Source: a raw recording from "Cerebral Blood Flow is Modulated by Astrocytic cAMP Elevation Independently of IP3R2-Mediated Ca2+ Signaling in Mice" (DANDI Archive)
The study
The authors express bPAC, a bacterial enzyme that makes cAMP under blue light, in mouse cortical astrocytes by AAV. They ask whether raising astrocyte cAMP changes vessel diameter, and whether this needs calcium release through IP3R2. Control mice, IP3R2 knockouts, startle and whisker stimulation are comparisons.

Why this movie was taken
It is one of many recordings of single blue-light pulses in bPAC and control mice, not chosen for what it shows. A 12-week male bPAC mouse under ketamine-xylazine is filmed from above over somatosensory cortex with a one-photon macroscope. The raw metadata lists an Itpr2 mutant strain (the IP3R2 gene); the caption does not say whether this animal is a knockout. Albumin-mScarlet labels plasma, so surface vessels are bright; astrocytes, cAMP and calcium are not shown. Left: fluorescence. Right: smoothed change from the first 18 s, -5% (black) to +5% (white), mid-grey none. Bright lines on both walls mean widening, dark lines narrowing, one of each movement. The clip covers 0-119.2 s, 150 frames 0.8 s apart, each averaging 4 raw frames. Blue light: 18.9-19.9 s; dimming of all vessels then is light leak. Sideways shifts were corrected and broad brightness changes divided out; slow, even vessel brightening can reflect background bleaching. Scale not recorded.

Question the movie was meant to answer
Does the diameter of surface vessels change after the blue-light pulse and, if so, in which vessels, in which direction, when and for how long?

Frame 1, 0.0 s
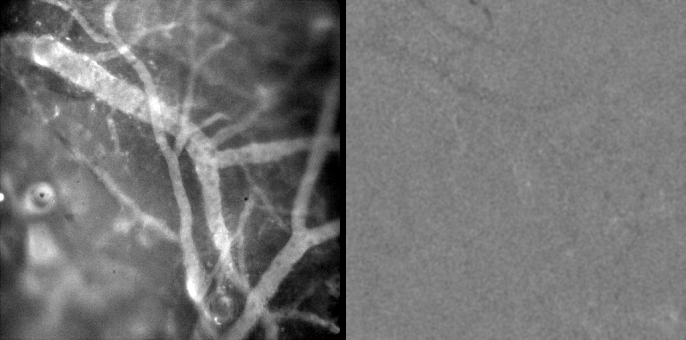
The pial vessels on the surface of somatosensory cortex are at rest here, carrying plasma labelled by albumin-mScarlet, so each bright outline is the lumen and not the wall. The broad, grainy vessel crossing the upper field is probably a vein, and the slimmer, even-calibre vessel that passes over it and runs down beside its continuation is probably an arteriole. The type of the large forked trunk is less certain.

Arterioles set local flow because rings of smooth muscle hold them partly constricted. The muscle narrows the lumen when its calcium rises and relaxes when calcium falls or potassium channels hyperpolarise it. Veins have little contractile muscle and mostly follow pressure and flow. Unseen astrocytes cover the surface beneath these vessels and wrap penetrating branches with endfeet, from which they can release vasoactive signals. The coming blue pulse should make bPAC raise cAMP inside the astrocytes, testing whether that alone changes vessel calibre, and whether IP3R2 calcium release is needed; this animal's genotype is not settled.

For now tone appears steady: the change map is almost uniform, with only faint traces along some vessels and no sustained paired wall lines. Ketamine-xylazine probably sets this resting calibre, so the baseline may differ from that of an awake mouse.

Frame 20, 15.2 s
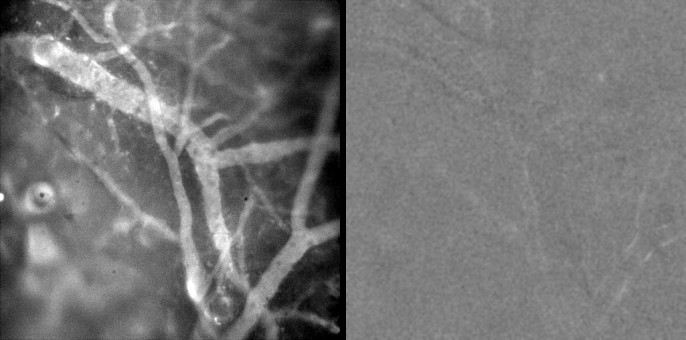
Before the blue pulse, smooth muscle is holding the pial vessels at a nearly constant calibre, so this stretch gives a quiet reference. Arteriolar width wanders by only about 1%, and no vessel develops lasting paired wall lines.

Twice, at 5.6 and 15.2 s, the slim arteriole and the forked trunk widen together by about 1-3% for a frame or two. Both walls move outward, so sideways movement does not explain it. These could be brief relaxations within spontaneous vasomotion, the slow waxing and waning of muscle calcium, or passive responses to pressure changes. They cannot be a bPAC response, because the light has not yet come on. That the trunk behaves like the arteriole favours an arterial identity.

The diagonal streak is not a diameter response. It appears at 4.8-5.6 s, 8.8-9.6 s and 13.6-14.4 s along the same curved course, and each time its bright front advances the same way within about a second. It is therefore probably a dim vessel, perhaps dural, that fills intermittently with labelled plasma.

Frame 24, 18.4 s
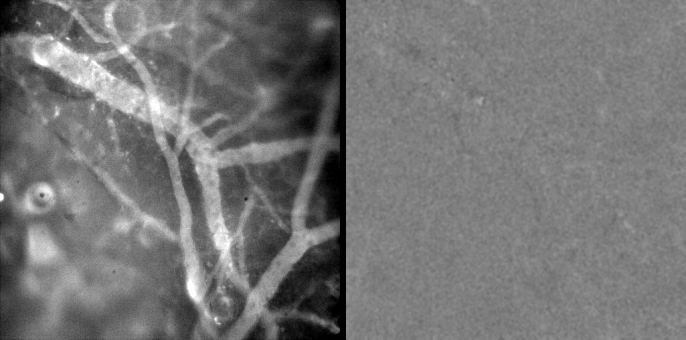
Arteriolar tone stays steady up to this last frame before the blue pulse, about half a second ahead of it. The brief widening of the slim arteriole and the forked trunk has largely gone by 16.0 s and does not return by 18.4 s, when both are within about 1% of their resting calibre. That is short for vasomotion, because slow calcium cycles in smooth muscle usually take several seconds to widen and narrow an arteriole. A passing change in arterial pressure, perhaps with breathing, would distend both vessels together and may fit better, but the movie records no pressure.

The probable vein shows only a small bright spot and a faint darker patch within its lumen, from about 16.8 s. These do not pair along its walls, so they are not a calibre change. Uneven packing of unlabelled red cells, which displace labelled plasma, could cause them, as could a small focus shift.

Widening that lasts more than a second or two would therefore stand out clearly against this baseline.

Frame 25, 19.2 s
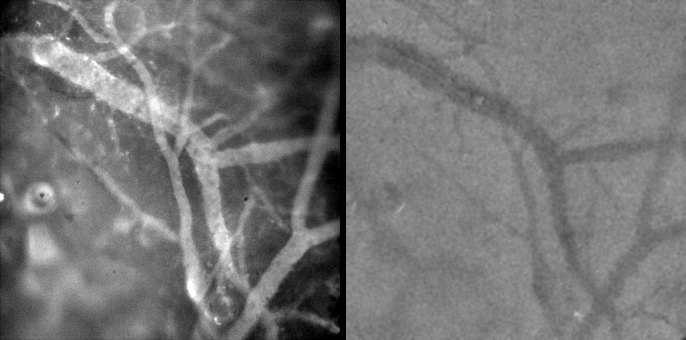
The blue pulse is now on, so bPAC in the astrocytes should be absorbing light and starting to turn ATP into cAMP, but the vessels show no calibre response yet. The probable vein, its side branch, the slim arteriole and the forked trunk all darken together, across the full lumen and most strongly in the bright vein. Constriction would instead darken the two walls, and mainly in vessels with contractile muscle. This is the light leak: added light, once divided out, lowers the contrast of labelled plasma, and could hide a small wall movement.

A delay would be expected anyway. In other work, bPAC makes cAMP within seconds and stays active for several to tens of seconds after the light ends, so the signal can outlast the pulse. It must then act through astrocyte effectors, probably PKA or Epac, and perhaps calcium, before any vasoactive signal reaches smooth muscle.

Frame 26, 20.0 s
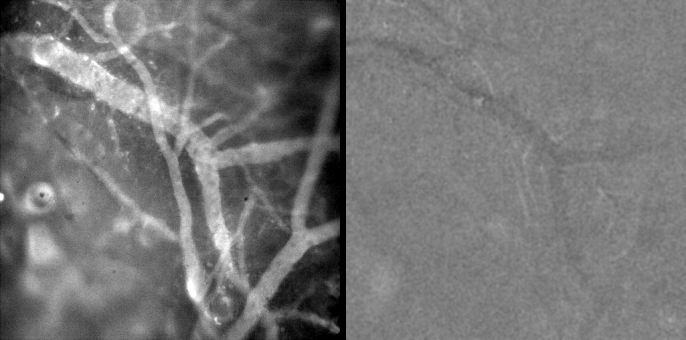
The slim arteriole may be starting to relax about a second after the blue light came on. As the general darkening clears, two faint bright lines run along both its walls where it descends beside the probable vein, and another follows one wall further up. Paired lines are what a widening lumen makes as labelled plasma moves outward. They are still as weak as the 15.2 s traces, so they must last before I call this dilation.

The forked trunk shows no such pair. The probable vein keeps only a weak dark band within its lumen, probably leftover light leak plus its earlier patchiness, not narrowing.

If real, the widening means smooth muscle calcium is falling, probably because astrocytes with raised cAMP released a relaxing signal. The onset is fast for that chain. In other work, blue light alone can dilate cortical arterioles, so only control mice could separate the two.

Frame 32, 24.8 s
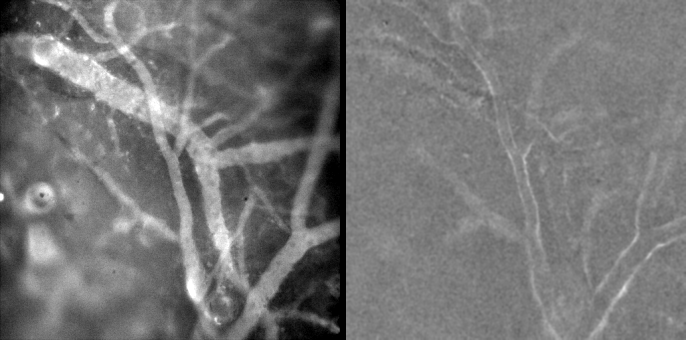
The smooth muscle of the pial arterioles is now relaxing, and the vessels are dilating. The faint widening of the slim arteriole at 20.0 s weakens but does not fully fade: its calibre stays about 2% above rest until 23.2 s. This may be the start of the response, though it barely exceeds earlier flickers. The clear rise comes at 24.0 s, about 5 s after the light came on, and by 24.8 s the arteriole is about 7% wider.

The forked trunk follows within about a second, reaching about 5% by 24.8 s with both walls and its branches outlined, so it is probably arterial too. The probable vein has widened by only about 1-1.5%, as expected of a vessel with little contractile muscle. Some blurred, probably deeper vessels brighten across their width, which may be widening seen out of focus.

This delay suits cAMP building up in astrocytes before a relaxing signal lowers muscle calcium, although a direct effect of blue light on the muscle, known from mice without light-sensitive proteins (PMC5290324), remains possible. Near-simultaneous onset suggests widespread activation, perhaps helped by electrical spread along vessel walls.

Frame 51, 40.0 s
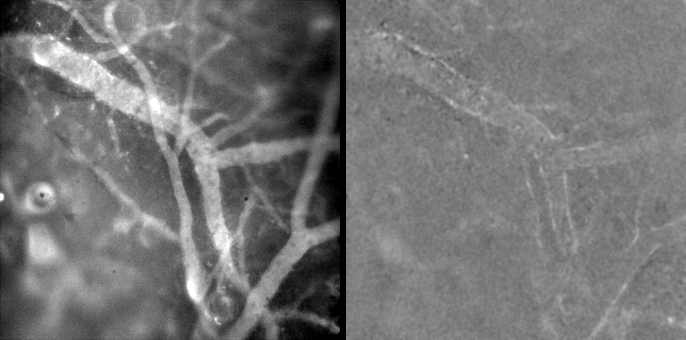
Blood passing through the relaxed arterioles is now probably distending the vein. The slim arteriole and forked trunk stay about 6-7% wider than at rest, with some waxing and waning, until 39.2 s, about 15 s after the clear rise. This far outlasts the one-second pulse, as lingering astrocyte cAMP or longer-lasting steps downstream of it would allow.

The probable vein's descending limb starts to widen about a second after the arterioles and reaches 3-4% by 27.2 s, with its upper segment near 2% and its side branch following more slowly. Arterioles first and vein slightly later suggests passive filling by raised flow and pressure rather than venous muscle relaxing, and strengthens the vein identification.

At 40.0 s both arterial vessels lose most of their widening within a single frame, falling to about 2%, while the vein keeps its calibre. So abrupt a fall could be a passing dip in pressure rather than returning muscle tone, so it must last to count as recovery.

The dim, probably dural vessel fills again at about 29.6, 33.6 and 37.6 s.

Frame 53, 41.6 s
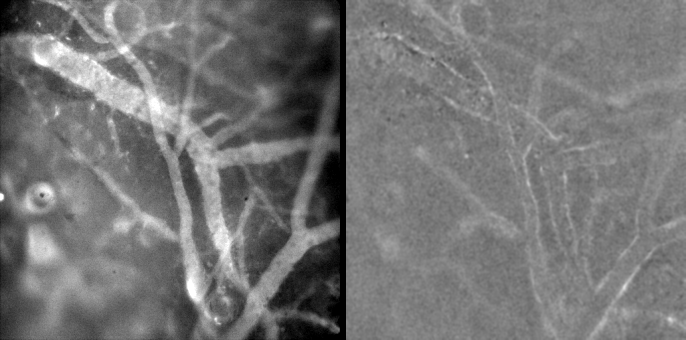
The arterioles are still dilated, so the loss of wall lines at 40.0 s was not recovery of muscle tone. Their widening stays small at 40.8 s, then returns together at 41.6 s to about 5-6% on both walls of the slim arteriole, including its upper stretch, and along the forked trunk. Blurred, probably deeper vessels brighten at the same time.

Smooth muscle is unlikely to contract and relax this abruptly across so many vessels. More probably, a brief fluctuation rides on a lasting dilation. A change in arterial pressure with heartbeat or breathing, sampled too slowly to follow, would affect the arterial tree together. Either heartbeat or breathing might also explain the brief widenings before the pulse.

The probable vein keeps its calibre and its fine lumen texture throughout, which argues against a focus shift and suits a steadily distended vessel that damps arterial pulsation. The bright diagonal band at 40.8 s follows the course seen before the pulse, its front again advancing the same way over about a second, so it is the dim vessel filling with plasma and not a calibre change.

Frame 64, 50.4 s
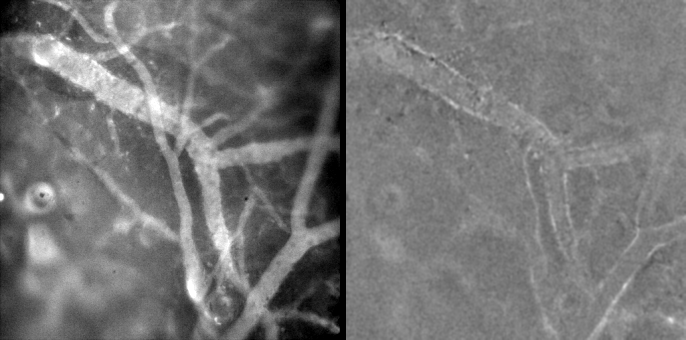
The arterioles stay dilated for about 30 s after the blue pulse, then their widening drops sharply. After a partial dip at 44.0 s, the slim arteriole and the forked trunk widen steadily to about 9-10% at 48.8 s, the largest dilation so far, so their smooth muscle is still relaxed. By 50.4 s they are back to 3-4%: the arteriole's upper stretch has lost its lines, and the blurred, probably deeper vessels stop brightening.

This resembles the dip at 40.0 s, which reversed, so I would not yet call it recovery of muscle tone. Dips at about 40, 44 and 50 s could be irregular vasomotion, and the climb before the last one, over several seconds, is slow enough for muscle. The sudden falls still fit breathing-related or aliased pulsation.

The probable vein does not follow these swings. Its descending limb widens slowly from about 3.5 to 5% across this stretch, which suits gradual venous filling behind the dilated arterioles. Its lumen brightness alone would not show this, since red-cell packing also changes it.

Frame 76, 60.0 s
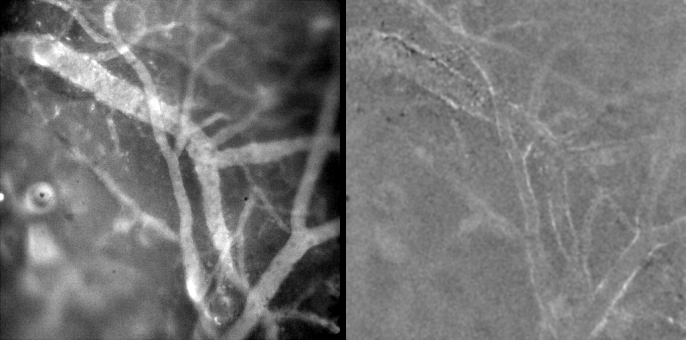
The arterioles remain able to dilate 40 s after the blue pulse, so the drop at 50.4 s was another dip and not recovery. They stay at about 3% until 52.8 s, widen again to 5-7% at 54.4-55.2 s with the slim arteriole's upper stretch included, and keep most of this until 57.6 s. At 58.4 s the arteriole falls to about 2.5% and the forked trunk to resting calibre, then both widen again by 60.0 s. Blurred, probably deeper vessels follow the same course.

Lows near 40, 44, 52 and 58 s are spaced unevenly, by about 4 to 8 s, somewhat faster than the roughly 0.1 Hz typical of vasomotion. The rise after 52.8 s takes a few seconds, so synchronised cycles of muscle calcium are plausible, although the abrupt dip at 58.4 s still fits aliased pulsation or a sudden pressure change.

The probable vein ignores these swings and stays about 4-5% wider in its descending limb and about 3% wider upstream, consistent with steady distension. Along its upper segment one wall still pairs bright with dark, so the descending limb is the better evidence.

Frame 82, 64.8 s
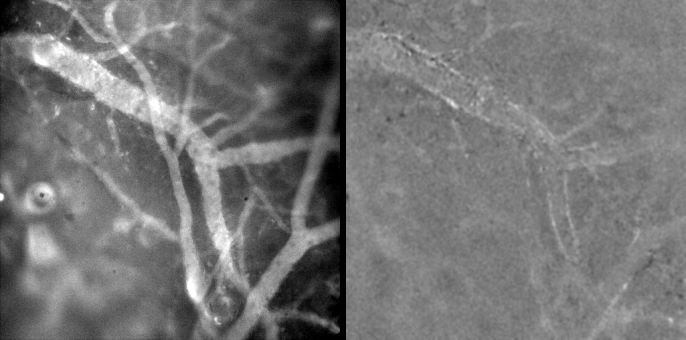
The arterial smooth muscle relaxes and then regains tone within about 5 s. Wall lines on the slim arteriole and the forked trunk strengthen together, peak at 61.6-62.4 s, weaken through 64.0 s and almost vanish by 64.8 s. This graded rise and fall suits synchronised muscle calcium cycles, probably coordinated through gap junctions along the vessel walls. The vein's steady lines argue against a focus shift as the main cause, though aliased pulsation is still possible.

The arterioles fall almost to baseline calibre, so my 41.6 s picture of small fluctuations on a lasting dilation now looks too simple: the swings are nearly as large as the dilation. The quiet period before the pulse suggests that the stimulus brought on or enlarged this cycling. A dark patch on one wall of the trunk is unpaired and does not show constriction.

The probable vein's descending limb keeps paired lines, consistent with a compliant vessel emptying slowly and smoothing out arterial swings.

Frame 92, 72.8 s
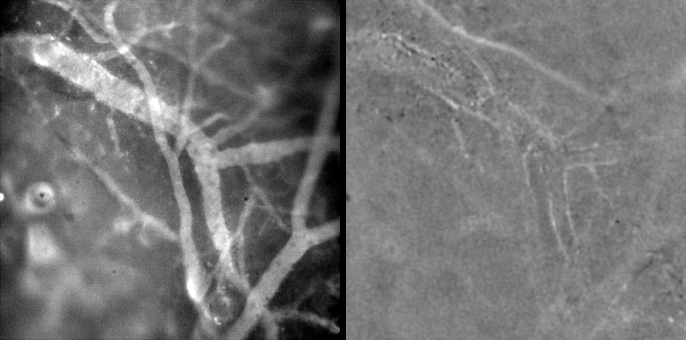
The arterial smooth muscle goes through another cycle of relaxation and recovery, so the arterioles can still dilate about 50 s after the blue pulse. The slim arteriole and the forked trunk are about 4% wider by 66.4 s and, after a slight dip, reach a smaller peak of 5-6% at 70.4 s. They are still wide at 71.2 s, lose nearly all of this by 72.0 s, and are already starting to widen again at 72.8 s.

Low points near 40, 44, 52, 58, 65 and 72 s are mostly 6-8 s apart, which keeps synchronised vasomotion plausible. The quick falls still leave room for aliased pulsation. Astrocyte cAMP probably declines more smoothly, so muscle calcium or membrane rhythms are likelier to set the beat.

The probable vein's descending limb keeps its paired lines at nearly 5% widening, so venous distension persists.

The diagonal streak at 67.2-68.0 s and 72.0-72.8 s is the same dim vessel that has filled every few seconds before and after the pulse, so it need not be a bPAC response. It has also filled at arteriolar peaks such as 48.8 s, so its filling shows no consistent tie to their calibre.

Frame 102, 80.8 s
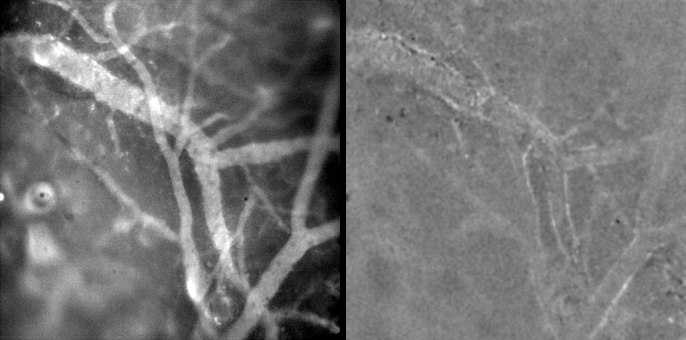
The arterioles still relax about a minute after the blue pulse, but their swings are irregular and smaller. The slim arteriole and the forked trunk widen again to about 4-5% by 74.4 s, fall to about 1% or less at 76.8 s, then regain 4-5% in the arteriole and 3.5% in the trunk at 79.2-80.0 s. By 80.8 s the arteriole is slightly narrower, with its lines surviving mainly on the wall facing the vein, while the trunk stays outlined. Lows less than 5 s apart weaken my case for a steady 6-8 s muscle calcium rhythm, and breathing or slow pressure waves could contribute. Smaller peaks suggest that the signal relaxing the muscle is fading.

The diagonal streak returns along the same course at 76.0-76.8 s, its front again moving on within about a second, so it is a fixed vessel, perhaps dural, and not something passing through. It fills this time as the arterioles narrow, but earlier fillings came at both wide and narrow moments.

The probable vein's descending limb stays about 5% wider, so its distension outlasts these swings.

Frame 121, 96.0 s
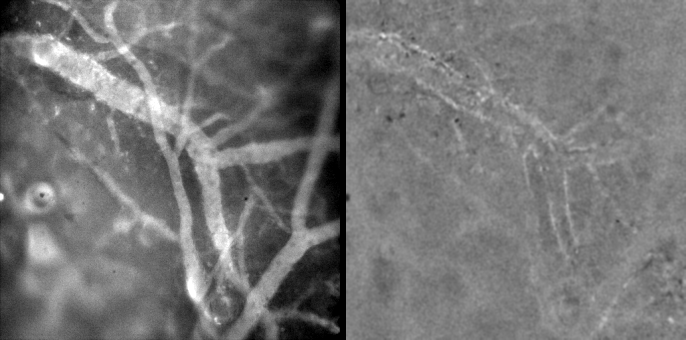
The arterial smooth muscle is probably regaining tone, because the arterioles' swings now reach smaller peaks. At 83.2 s, more than a minute after the blue pulse, the slim arteriole and the forked trunk are still nearly 4% wider. They dip at 84.8 s, return to about 3-4% at 86.4 s, and drop to near resting calibre at 87.2 s. At 89.6-90.4 s the trunk and its branches briefly narrow by about 2% below rest, with both trunk walls slightly inward, and the arteriole by about 1%. Both then widen again at 92.0 s, the arteriole by about 4.5% and the trunk by 2.5%, and are near rest at 94.4 s, with the arteriole only about 2% wide at 96.0 s. A falling astrocyte cAMP signal would let muscle calcium rise and the dilation shrink in this way.

The probable vein's descending limb stays about 5% wider even when the arterioles are at or below rest. Slow emptying after passive filling may not be the whole explanation for such a steady width. A lasting fall in venous tone is possible. Even bleaching should change lumen brightness more than wall position, but slow focus drift could still contribute.

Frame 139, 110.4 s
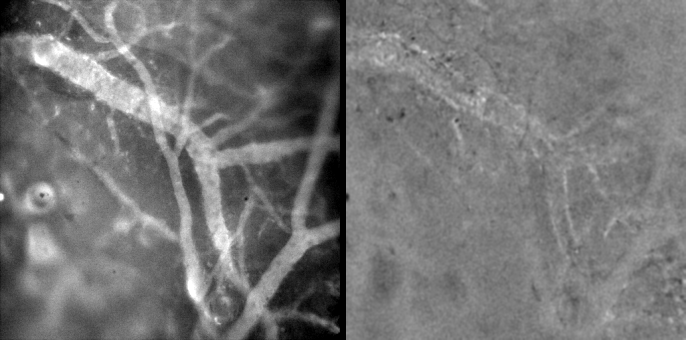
The arterial smooth muscle has now regained most of its tone, about 90 s after the blue pulse. The slim arteriole still relaxes weakly, by about 2% at 98.4 s and nearly 3% at 101.6-102.4 s, mainly visible on its vein-facing wall, but this fades through 105.6-108.0 s. At 110.4 s it is about 2% narrower than at rest. The forked trunk holds a thin line along one wall until 108.0 s, then shows only diffuse brightening, which does not indicate calibre. Successively weaker peaks strengthen the case for recovery, probably as astrocyte cAMP falls and muscle calcium rises. The final narrowing is no larger than the resting fluctuations before the pulse and brings no clear paired dark lines, so it is not evidence of active constriction.

The dim, probably dural vessel fills again at 100.0-100.8 s.

The probable vein's descending limb stays outlined but narrows, from about 5% above rest at 98.4 s to about 3.5% at 110.4 s. This could be the start of venous emptying as arteriolar flow falls, some seconds behind the arterioles. Broad lumen brightening upstream and a new unpaired line near the trunk's fork leave room for a small focus shift.

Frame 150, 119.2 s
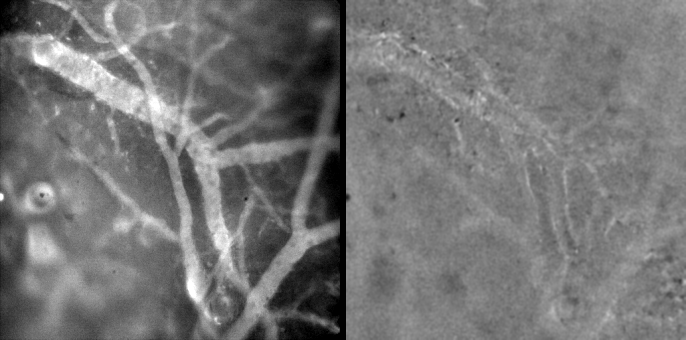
The arterial smooth muscle keeps most of its regained tone to the end, about 100 s after the blue pulse, with one further weak relaxation. The slim arteriole and the forked trunk stay about 1-1.5% below resting calibre until 114.4 s, within the range seen before the pulse. Both then widen, peaking at 116.8 s at about 4% in the arteriole and 2.5% in the trunk, and are back within about 2% of rest by 119.2 s. Both walls of each vessel move outward at 116.8 s, so displacement does not explain it. Small residual swings suit fading astrocyte cAMP, but similar, smaller ones occurred before the pulse.

The dim, probably dural vessel fills at 112.8-113.6 s while the arterioles are narrow and at 116.0 s as they widen, so its filling does not follow arteriolar calibre.

The probable vein's descending limb remains outlined on both walls but settles at about 3.3% above rest, down from about 5%, and its side branch also narrows, while the upper segment stays about 2% wider. Venous distension thus outlasts the arteriolar response and has begun to decline, which suits slow passive emptying, though slow focus drift cannot be excluded. Matched controls are needed to separate bPAC from blue light itself.

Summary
Smooth muscle sets arteriolar calibre; bPAC should raise astrocyte cAMP, which may release signals that relax this muscle. Here only the plasma-filled lumens are seen. Before the blue pulse at 18.9-19.9 s, calibre was nearly steady (about 1%), apart from brief widenings of 1-3% at 5.6 and 15.2 s. All vessels darkened at 19.2 s from light leak. The slim arteriole was about 2% wide from 20.0 s, then it and the forked trunk, probably also arterial, widened clearly at 24.0-24.8 s and averaged 6-7% until 39.2 s. Their muscle stayed relaxed on average for about a minute, but with synchronous swings: peaks near 48.8 (9-10%), 55, 62, 70, 74 and 80 s, and lows near 40, 44, 52, 58, 65, 72 and 77 s. Later peaks shrank, calibre briefly fell about 2% below rest near 90 s in the trunk, and by about 105-110 s tone was mostly regained, with a weak widening at 116.8 s. The probable vein widened from about 25 s, slightly after the arterioles, peaked near 5% in its descending limb at 92-103 s and fell to about 3.3% by the end, probably through passive filling and slow emptying.

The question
Mostly answered for this recording. After the pulse, the slim arteriole and forked trunk widened on both walls. The clear rise came about 5 s after light onset, with a possible weak start within about a second; the peak was 9-10% at 48.8 s; the average widening declined from about 6-7% at 26-40 s to 4% at 60-80 s and near zero by 104-110 s. No vessel showed sustained constriction. The probable vein's descending limb widened from about 25 s, more slowly and longer, with smaller changes upstream and in the side branch; slow focus drift may contribute. Another recording of the same mouse also showed arteriolar widening that faded by the end, whereas two control recordings, one with a shorter pulse, showed no comparable paired wall lines. That favours bPAC over light alone, but the controls are few and their vessels may not match, and blue light can itself dilate surface arterioles (PMC5290324). The movie cannot give absolute diameters, show astrocyte cAMP, or test IP3R2, because this animal's genotype is unsettled.

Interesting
1. The arterioles swung together between near-resting and dilated calibre, about every 4-8 s and with about twice the amplitude seen before the pulse, while the vein did not follow. The stimulus may have enlarged vasomotion through coupled muscle calcium cycles. Confidence is high that the swings are real, low on cause, since breathing, pressure waves or aliased pulsation could contribute. Test with full-rate diameter traces, respiration and blood pressure recording, muscle calcium imaging and gap-junction block.

2. The probable vein's widening outlasted the arteriolar response and had only begun to decline by the end. Slow filling and emptying or lowered venous tone could explain it. Confidence is moderate that it is real, low on mechanism. Test with longer recordings, focus-tracked venous diameter, red-cell velocity and unstimulated sessions.

3. A dim vessel along one diagonal course filled briefly about 19 times, first at 4.8, 8.8 and 13.6 s, before the pulse, and usually every 3-8 s afterwards, its bright front always advancing the same way. It is probably a fixed, perhaps dural, vessel receiving plasma in bursts. Confidence is high that it is a fixed structure, low on mechanism; its fillings had no clear relation to arteriolar swings, and its presence before the pulse argues against a bPAC response. Test with depth-resolved two-photon imaging and respiration-locked averaging.

